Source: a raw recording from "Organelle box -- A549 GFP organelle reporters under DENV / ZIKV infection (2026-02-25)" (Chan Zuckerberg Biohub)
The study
Live A549 human lung adenocarcinoma cells, each well carrying one GFP-tagged organelle marker, were imaged in 3D every 6 h on a spinning-disk confocal in two uninfected wells, a Dengue-virus well and a Zika-virus well.

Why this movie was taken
It is one field of many in a survey of organelle reporters under infection, not chosen for what it shows. This field is from well D1, to which Zika virus was added; dose is not given, and filming began a few hours after virus addition. Other fields with this marker cover Zika (D1), Dengue (C1) and uninfected control (A1, B1). Left: GFP-tagged EDC4, a P-body marker, as a maximum projection that may not span the full cell depth (gamma 0.7; brightest parts can saturate). Right: label-free phase reconstructed from brightfield, one plane. No channel reports which cells are infected. Only 4 frames, at 0, 6, 12 and 18 h after the first; cells can move, divide or detach unseen between them. 0.352 µm per pixel; fluorescence is reduced in size. Contrast is fixed across movies; bleaching, drift and focus are uncorrected.

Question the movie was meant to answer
Do the distribution and level of EDC4-GFP, and the cells' shape and number, change over 18 h in a Zika-virus well, and if so how, compared with uninfected wells?

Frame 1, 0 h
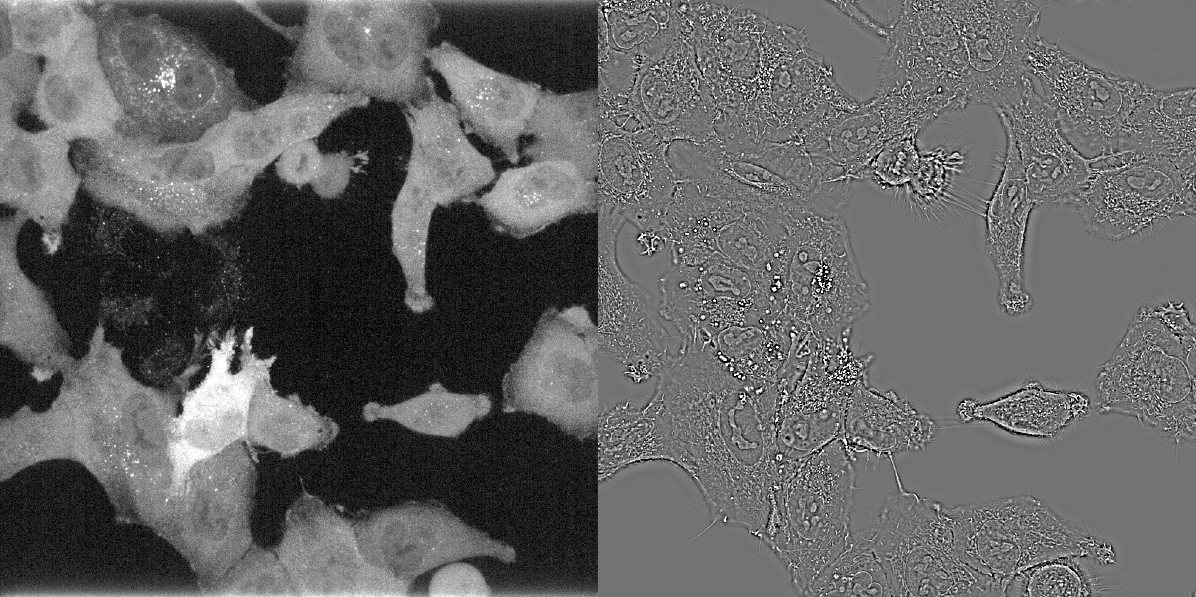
These A549 lung cancer cells carry GFP on EDC4, a scaffold of the mRNA-decapping machinery. EDC4 helps bring the decapping enzyme DCP2, its activator DCP1 and the exonuclease XRN1 together. P-bodies are condensates of these proteins with untranslated mRNA, and they exchange molecules with a soluble pool. Zika virus replicates its RNA on ER membranes in the cytoplasm. In other work, flaviviruses reduce or disperse P-bodies, and their RNA stalls XRN1. The experiment asks whether that balance and cell survival shift here.

Most EDC4-GFP is now diffuse in the cytoplasm and dimmer over nuclei, with puncta that vary between cells: one large cell holds a dense cluster beside its nucleus, while others show few. Levels differ too, since one cell far outshines its neighbours. A central group is nearly dark, though phase shows spread cells with nuclei, nucleoli and many refractile droplets or vacuoles. They probably lost or silenced the reporter, or are stressed; their faint specks could be autofluorescence.

Most cells remain attached and spread, some with ruffled or spiky edges. Two touching rounded cells could be dividing or detaching. With no infection marker and only hours since virus addition, none of this can yet be assigned to Zika.

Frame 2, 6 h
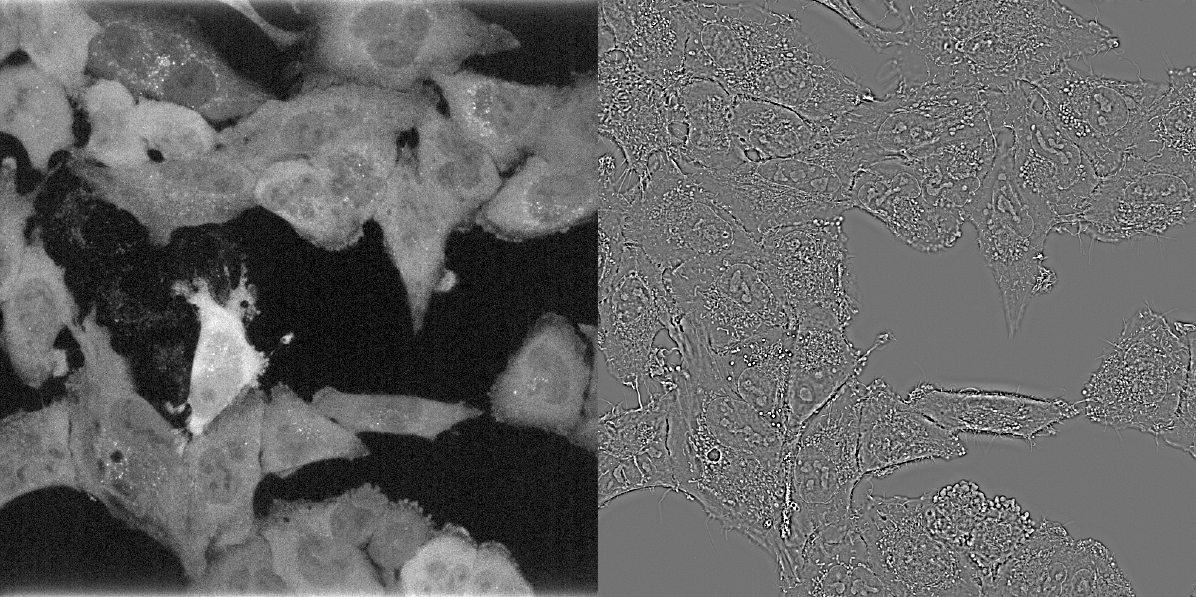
Over these 6 h the cells keep migrating, spreading and probably dividing, with no collapse of the cell layer. Near where the two rounded cells touched, two flattened cells now lie side by side, which favours mitosis over detachment, although the division itself went unseen. At the bottom edge, a pair of bright spread cells fills the place of another smooth rounded cell, probably a second division. The bipolar cell has lengthened and touches a neighbour. Two adjoining cells near the lower edge are covered in blebs, which could mean re-spreading after division, stress or early death.

P-bodies change unevenly. The large cell's dense perinuclear cluster is sparser and the elongated cell below it has lost most of its puncta, while diffuse EDC4-GFP persists in both. Other cells keep clear foci. The brightest cell shows some too, but its signal was partly saturated at 0 h, so they need not be new. P-bodies disperse and reform as untranslated mRNA varies, so this may be ordinary turnover, an early viral effect, or partly focus.

The nearly dark cells remain spread, with fewer refractile droplets, so reporter loss or silencing now looks likelier than stress.

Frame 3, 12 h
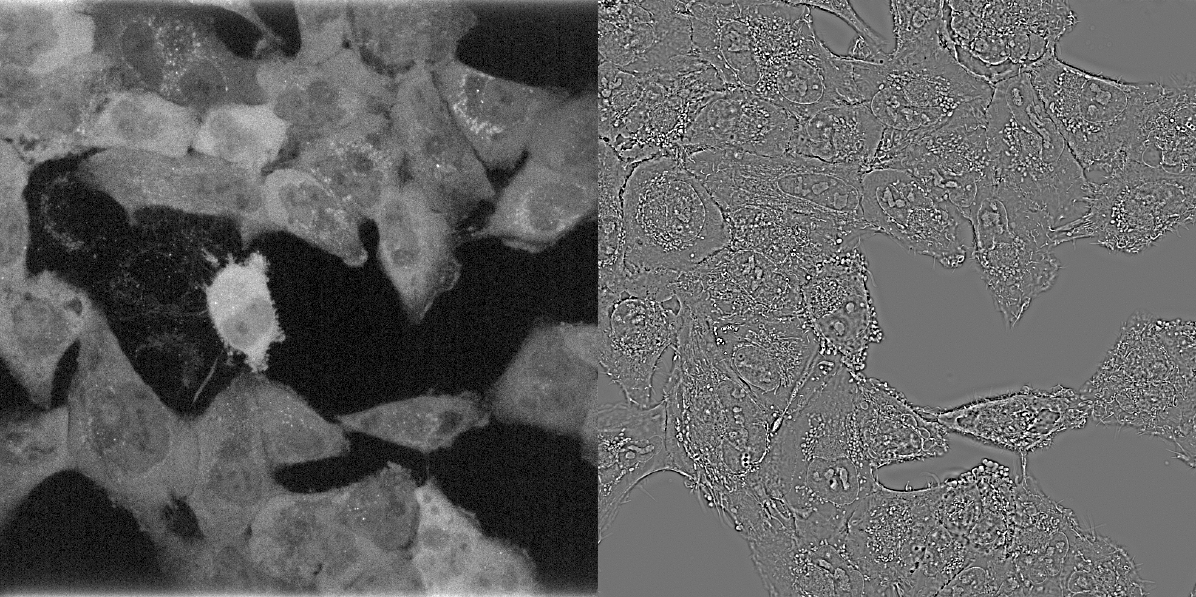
The cell layer is mostly still remodelling, but a few cells show what may be early injury. The brightest cell has withdrawn its long, lobed protrusions and lower tip, becoming compact with a spiky margin. A thin EDC4-GFP-filled strand beside it is probably a retraction fibre, left where adhesions held as the cell body pulled away. The cell keeps an intact nucleus, so migration or a change in adhesion fits at least as well as damage. The large cell at the top has drawn in from its neighbours, opening a gap along its lower border. The elongated lower cell now holds an EDC4-GFP-poor compartment about 8 µm across without visible nucleoli, probably a vacuole. The blebbing near the lower edge has shrunk to a smaller patch and those cells stay attached, which favours re-spreading or recovery over death.

P-bodies again change cell by cell. Foci are plentiful beside the nucleus in the upper-right cell and clearer in the elongated lower cell, but the large lower-left cell has lost its bright ones. Gain and loss side by side argue against uniform dispersal, though infected cells could be a minority, and focus may contribute.

The nearly dark cells remain spread, further supporting reporter loss or silencing.

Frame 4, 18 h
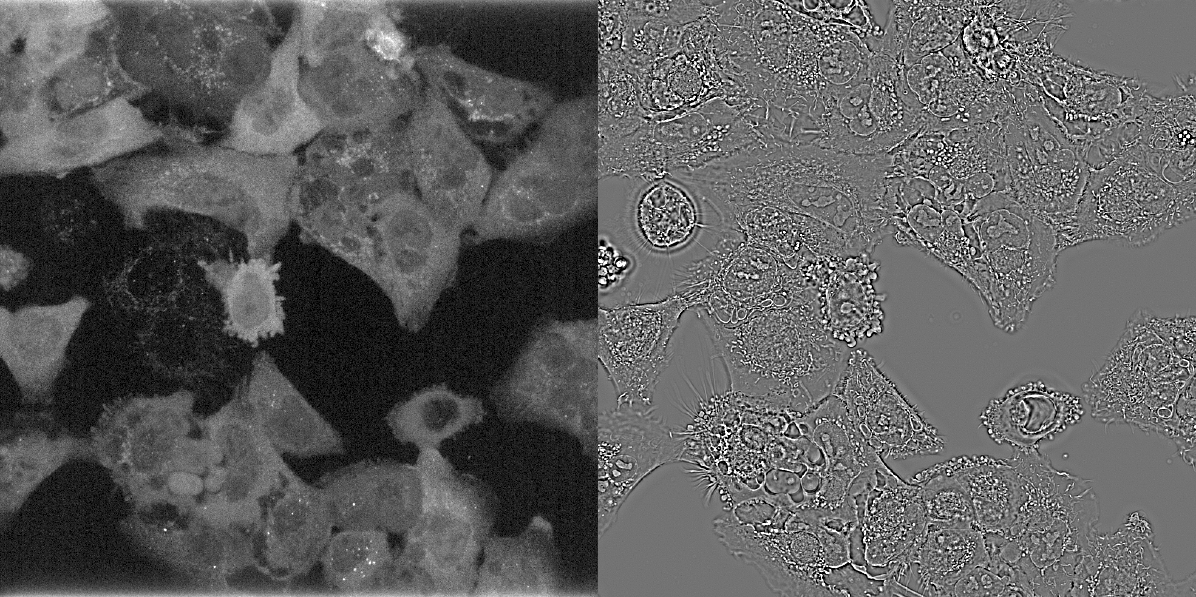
Several cells now look damaged. Large vacuoles, poor in EDC4-GFP, crowd the cytoplasm of a central cell, and a vacuolated group at lower left has pulled back, leaving fine retraction fibres; some round bodies there are brighter than nearby cytoplasm. The elongated lower cell has shrunk and blebbed around its EDC4-GFP-poor compartment, now about 12 µm across and probably a vacuole. The brightest cell is ringed with blebs. A blebbed cell or fragment at the left edge is probably dying. So is a bright, rounded body at the top, which lies where the retracted large cell stood, with fine fibres fanning from it.

In other work, Zika swells ER-derived vacuoles before a paraptosis-like death (PMC6971992). That fits, and three uninfected fields imaged alike show no such vacuolation, so phototoxicity alone is less likely; local stress or a well effect remains possible. One nearly dark cell has rounded smoothly, from mitosis or injury; its neighbours stay spread, with faint perinuclear threads more like autofluorescence than P-bodies.

Diffuse EDC4-GFP is now about a third dimmer than at 0 h, beyond the 6–12% loss in the uninfected fields. P-body foci remain bright in some cells, including one near the bottom edge, so field-wide dispersal has not occurred.

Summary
EDC4 scaffolds the mRNA-decapping machinery, so EDC4-GFP reports both a diffuse cytoplasmic pool and the P-bodies that condense from it with untranslated mRNA. At 0 h most cells held mainly diffuse EDC4, and foci varied widely, from a dense perinuclear cluster to almost none. By 6 h that cluster was sparser, while other cells kept their foci. Two flattened cells now lay near where two rounded cells had touched, which favours an unseen division. At 12 h some cells had clear foci while others had lost theirs. The brightest cell had withdrawn its protrusions, and blebbing near the lower edge had lessened without detachment. Most cells were still remodelling, but a large cell at the top had retracted and the elongated lower cell had gained a probable vacuole. By 18 h damage was plain: large vacuoles filled a central cell and a retracting lower-left group, a blebbed body lay at the left edge, and a bright rounded body at the top was probably dying. Zika replicates on ER membranes, and ER-derived vacuolation is known from other work (PMC6971992), but the vacuoles' origin here is unproven.

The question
The movie answers this partly. EDC4-GFP distribution changes cell by cell: foci are lost and gained between 0 and 12 h and persist in some cells at 18 h, so there is no field-wide P-body dispersal. Loss of foci is not specific to this well: countable foci per cell area fell to about 60% here but below 40%, close to noise, in three uninfected fields. Diffuse signal fell by about 37%, and by about 29% in a second Zika field, against 6–12% in the uninfected fields, so bleaching under the same imaging schedule is unlikely to explain it alone. Zika infection strongly represses host translation in other cells (PMC5225315), which could lower the reporter; focus, cell shape and well effects remain possible. Cell shape changes most clearly between 12 and 18 h, with vacuolation, retraction and rounding, which the uninfected fields lack apart from rounding that looks mitotic. Cell-covered area rose from about two-thirds to four-fifths by 12 h, then stalled, while uninfected fields kept filling; this field began more crowded, and net cell number is unresolved because cells divide, move and cross the field's edges. The contrast fits a Zika effect, but it rests on one infected well without an infection marker, so no single cell's change can be assigned to the virus.

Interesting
1. Vacuolated cells at 18 h lie in patches beside spread, unvacuolated cells, and are absent from three uninfected fields. This could reflect local viral spread, uneven infection timing or shared local stress. The patchiness is fairly clear, its cause uncertain. Staining the same field for viral envelope protein or double-stranded RNA, with an ER marker, would test it.

2. Some round bodies in the lower-left group, the largest about 11 by 8 µm, are modestly brighter in EDC4-GFP than nearby cytoplasm at 18 h, whereas the vacuoles are dim. They could be cytoplasm trapped between vacuoles, blebs, engulfed cell fragments or, less likely, giant condensates. I am moderately sure of the contrast, not of their identity. Full z-stacks, membrane dye, DCP1A staining and photobleaching recovery would separate these.

3. The nearly dark cells stay mostly spread, though one rounds by 18 h, and their faint perinuclear specks look more thread-like at 12–18 h. Reporter loss or silencing with mitochondrial or other autofluorescence is likely; the change in pattern is less certain. Anti-EDC4 staining, reporter genotyping and imaging unlabelled parental cells would test this.

